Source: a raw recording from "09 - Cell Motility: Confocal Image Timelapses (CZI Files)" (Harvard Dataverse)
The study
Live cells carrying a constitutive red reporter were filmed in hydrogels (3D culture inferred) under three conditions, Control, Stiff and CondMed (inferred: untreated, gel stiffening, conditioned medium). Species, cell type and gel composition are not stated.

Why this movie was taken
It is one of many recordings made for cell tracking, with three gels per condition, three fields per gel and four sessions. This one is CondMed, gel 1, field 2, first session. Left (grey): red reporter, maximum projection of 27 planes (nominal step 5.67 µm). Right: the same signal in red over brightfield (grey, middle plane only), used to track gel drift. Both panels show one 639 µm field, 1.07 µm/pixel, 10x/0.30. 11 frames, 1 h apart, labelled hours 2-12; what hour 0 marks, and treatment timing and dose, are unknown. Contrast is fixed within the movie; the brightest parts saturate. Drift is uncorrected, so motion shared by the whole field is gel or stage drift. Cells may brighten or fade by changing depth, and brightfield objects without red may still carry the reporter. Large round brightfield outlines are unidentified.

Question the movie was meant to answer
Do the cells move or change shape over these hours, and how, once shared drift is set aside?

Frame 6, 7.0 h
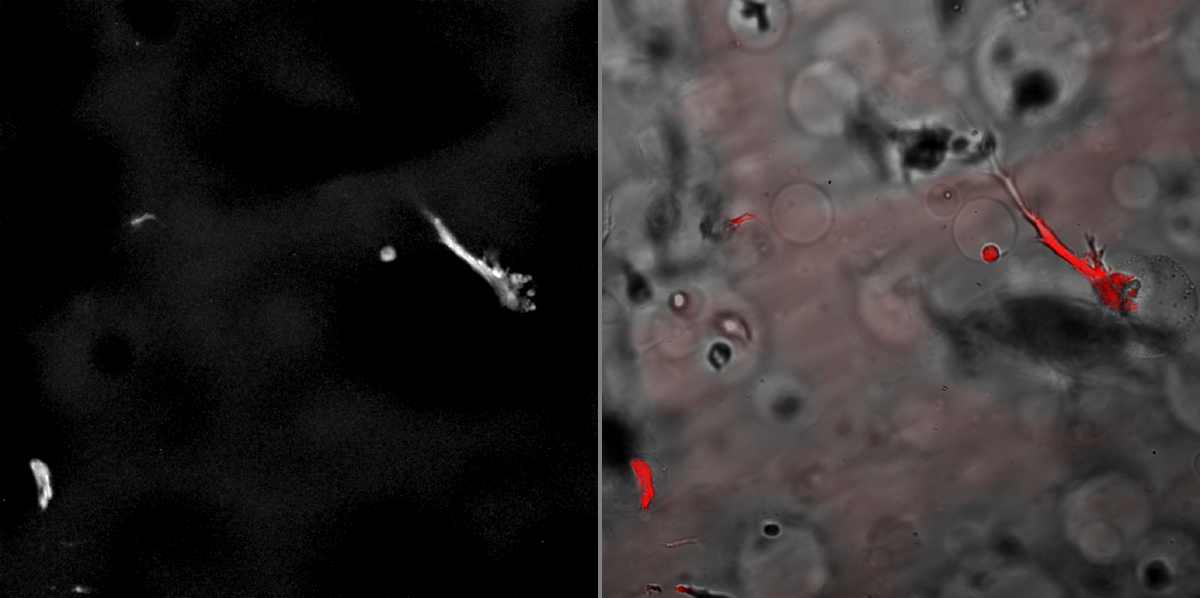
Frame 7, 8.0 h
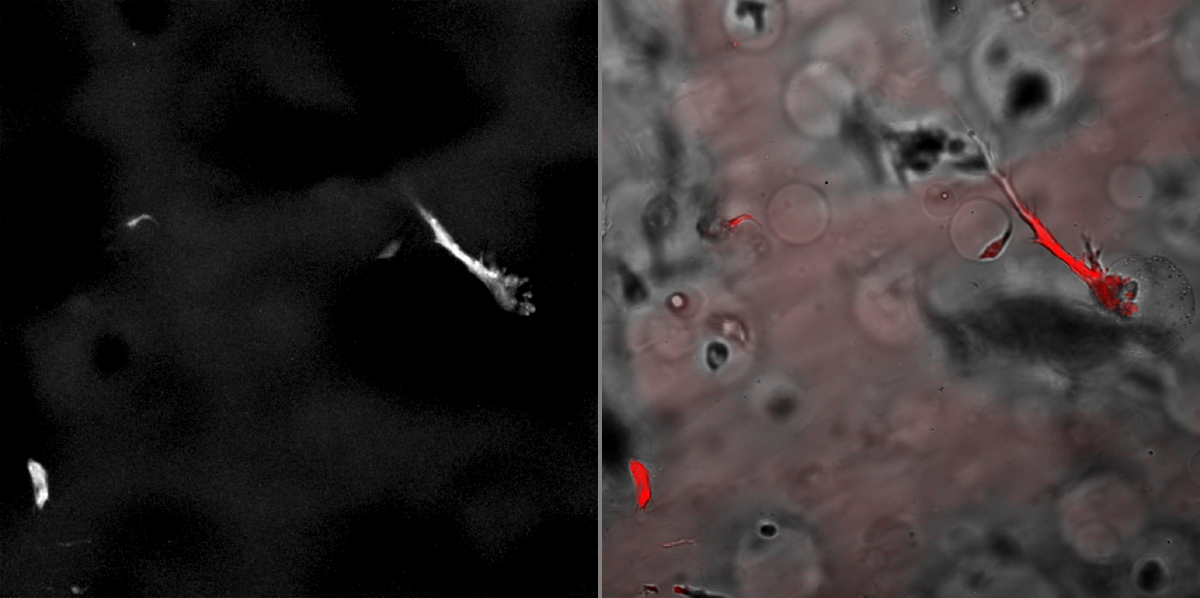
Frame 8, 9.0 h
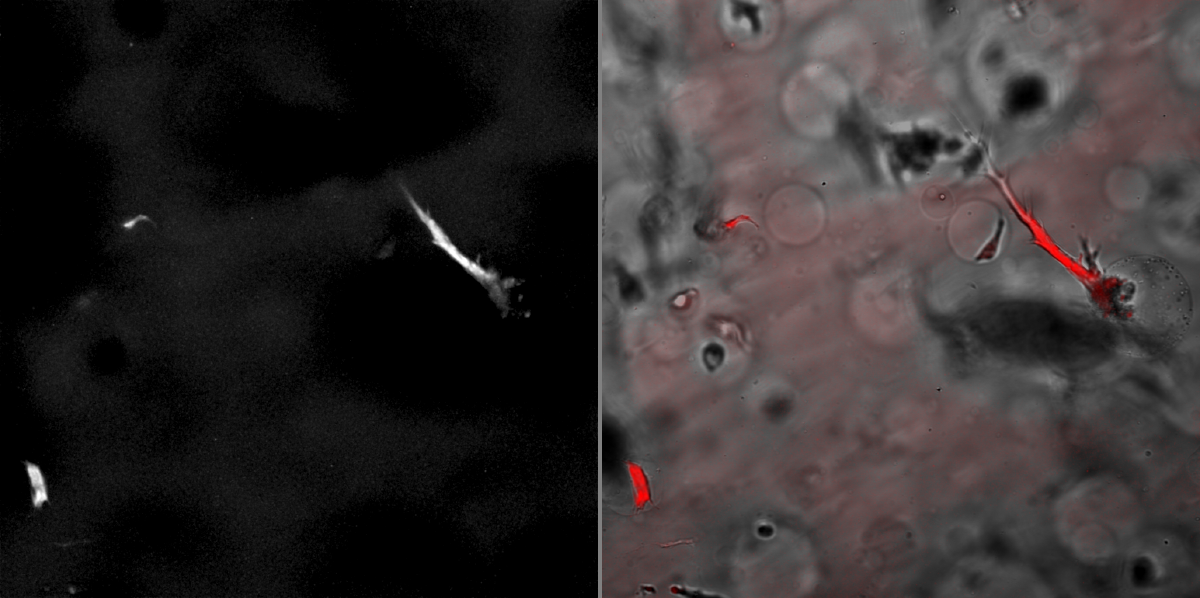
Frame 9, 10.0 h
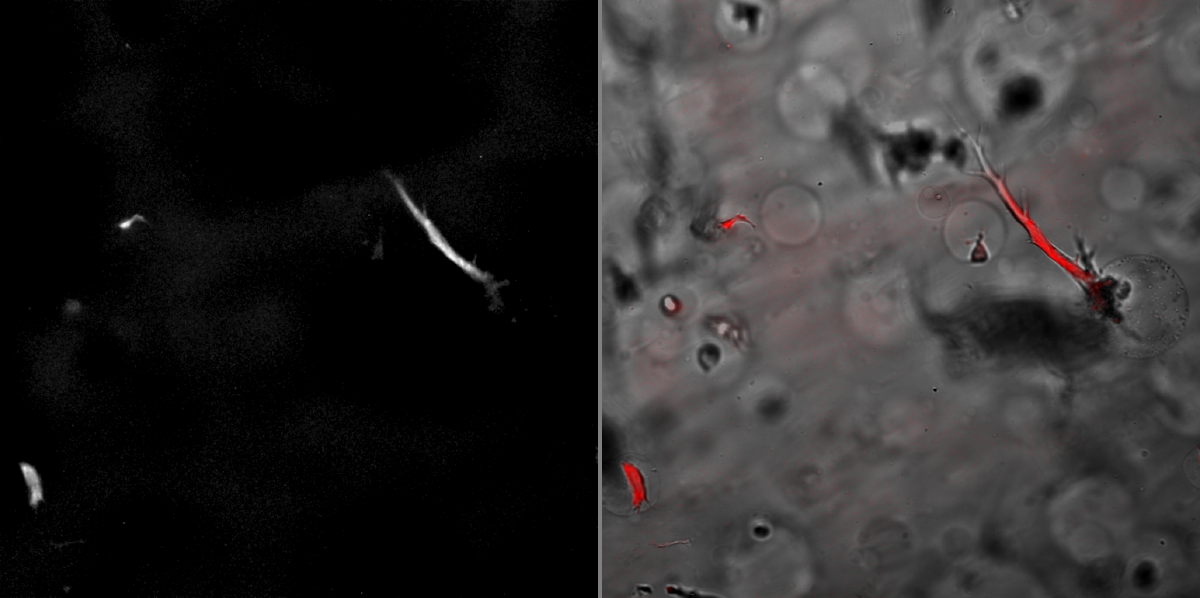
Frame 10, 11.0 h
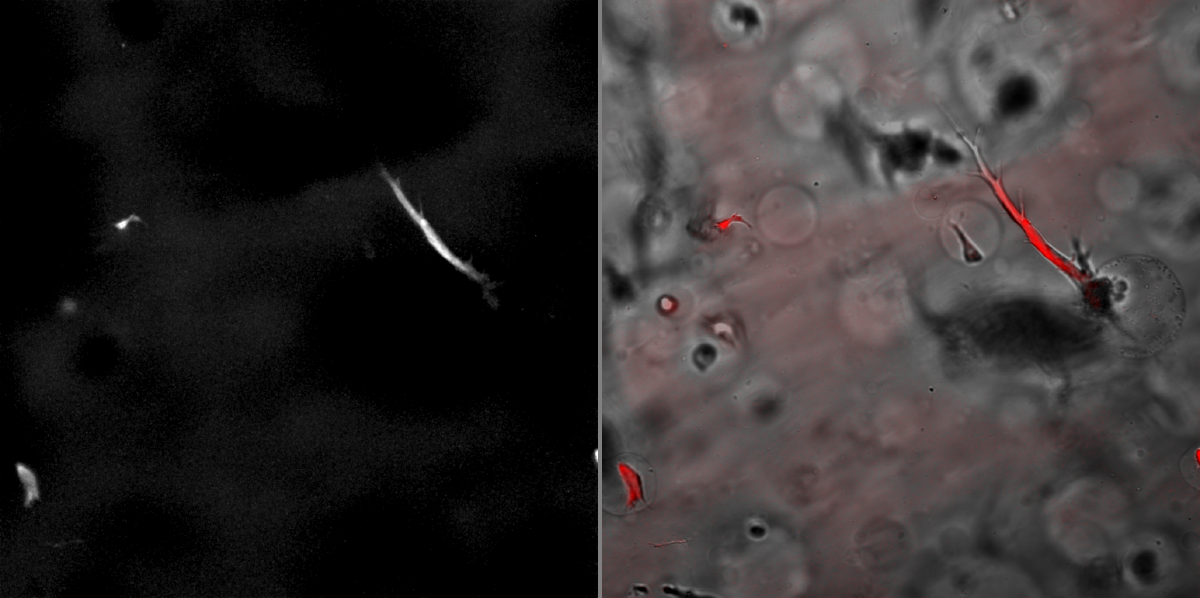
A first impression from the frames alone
A cell that keeps changing shape loses its reporter while it remains outlined in the middle-plane brightfield. In the frames, the compact cell saturates the display at 2-5 h, is clearly dimmer as a ball at 7 h, and is almost or fully undetectable by 11-12 h. Its dark body stays well outlined in brightfield and still goes from spindle to contracted wedge to Y shape. The notes favour depth drift. However, the background says brightfield is the middle plane and the reporter is a projection of 27 planes at a nominal 5.67 µm. If those refer to the same stack, a cell readable in the middle plane should be well inside the projected range, so depth loss is a strained explanation. The alternatives, all inferred, are a real loss of cytoplasmic reporter (leakage during the 6-7 h collapse, shedding, bleaching or reduced expression) in a cell that stays motile, or a mismatch between the brightfield plane and the fluorescence stack.

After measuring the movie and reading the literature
Cell fades probably because the gel drifts in depth
A small cell's red glow disappears while its outline stays visible, but several other objects in that same gel also fade or light up in turn as its focus shifts, so the gel is probably sliding through a limited imaged depth rather than this cell losing its red protein.

The decisive test, finding the cell in the separate planes, could not be run. What follows is inference from a maximum projection and one brightfield plane, and those two excerpts could by themselves create the whole effect: the projection hides depth, and brightfield also shows objects outside the imaged depth.

The first reader's observation is correct for this one cell. Its summed red falls from 189 at 5 h to 79 at 7 h, 12 at 9 h and 0.4 at 12 h, while it keeps changing shape and stays outlined.

The interpretation as a special loss of reporter is not supported. In the same field, 4 of 5 measured red regions end below their peak and 1 rises from zero; the lit stretch slides along the large cell's process, and the cell's dark body loses red while still outlined. In the sister field of the same gel, 5 of 8 red objects end at 0-3% of maximum and 2 rise from zero. One large cell there goes completely dark with its outline still visible as a neighbour sharpens and reddens. Among 18 objects in four other gels there is no comparable loss.

Focus was tested where there is no red. Sharpness changed clearly in 79 of 162 and 84 of 148 patches in the two gel 1 fields, some sharper and some blurrier, against 7-23 of 150-175 in the four other gels. Lateral drift is also larger, about 37 um against 4.5-12.5 um. Focus shift and red turnover therefore occur together, but in only one gel, so this is an association with two fields and not an independent replicate.

Some measurements go against a simple version. In the main field the four fading regions, the compact cell included, do not blur as they fade; their edge gradients run opposite to red (Spearman -0.50 to -0.76), and the five lost objects in the sister field are mixed. A brightfield plane offset from the fluorescence layer would reconcile this, but was not tested. A single tilted plane does not fit, and I withdraw tilt. Dark haze near large masses shows that attenuation may contribute.

I put shared axial drift at about 90% as the main cause. Leakage at the 6-7 h collapse is not needed, since dimming is visible at 6 h, before the ball; a partial real loss remains possible at about 5%.

The record itself warns of uncorrected focus drift and cells fading by leaving the imaged depth. The nearest paper opened describes focus drift in yeast recordings. Nothing new in biology is left. In these two fields, disappearing red should not be scored as reporter loss without the planes.

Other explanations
(a) Real reporter leakage or membrane rupture in this cell as main cause: about 3%. Loss is visible at 6 h before the ball, is gradual, and the cell keeps changing shape. Not tested with a membrane dye. (b) Bleaching or reduced expression as main cause: about 2%. One main-field region and two sister-field regions rise from zero in the same movies, and 18 objects in four other gels show no comparable loss. (c) Local attenuation by opaque masses: about 3% as main cause; haze is dark around large out-of-focus masses, so it may contribute. (d) The compact cell moving in z by itself: about 15% as an added component and about 2% as sole cause; it is motile inside the outline. (e) Illumination or gain change: a dip at 10 h is shared by most objects and haze peaks near 8-9 h, but this cannot make some objects fade and others appear; contributor only. (f) Redistribution of reporter within the large cell: possible for that cell, but does not explain the unconnected objects. (g) The first reader's argument that a middle-plane outline guarantees a place inside an evenly sensitive 147 um stack: stationary outlined bodies go dark in both gel 1 fields, so the guarantee does not hold there; why is unknown.

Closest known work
Nearest opened: PMC5943362 (passages), which attributes loss of focus in time-lapse to thermal drift, uneven surfaces and 3D cell motion, and corrects 40 um of drift over 24 h. Same: focus drift in long recordings. Different: yeast in brightfield with autofocus; no gel and no fluorescence loss. PMC5358112 (passages): fixed z-direction culture to steady kidney explants for confocal time-lapse; same technical concern, different sample. PMC9977871 seen as abstract only, loosely related. Nothing is left as new biology; what remains is a caution for gel 1 of this dataset.

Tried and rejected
Edge gradient of each red cell as a focus measure: confounded by shape, and contrary to simple defocus in the main field; replaced by red-free patches. Radial profile of the round outline: poor fit at 2-4 h and flat afterwards, so no evidence either way. Plane fit for a tilted gel: not supported, so the earlier claim of tilt is withdrawn. Global bleaching: rejected by rising objects. Axial speed: not measurable.

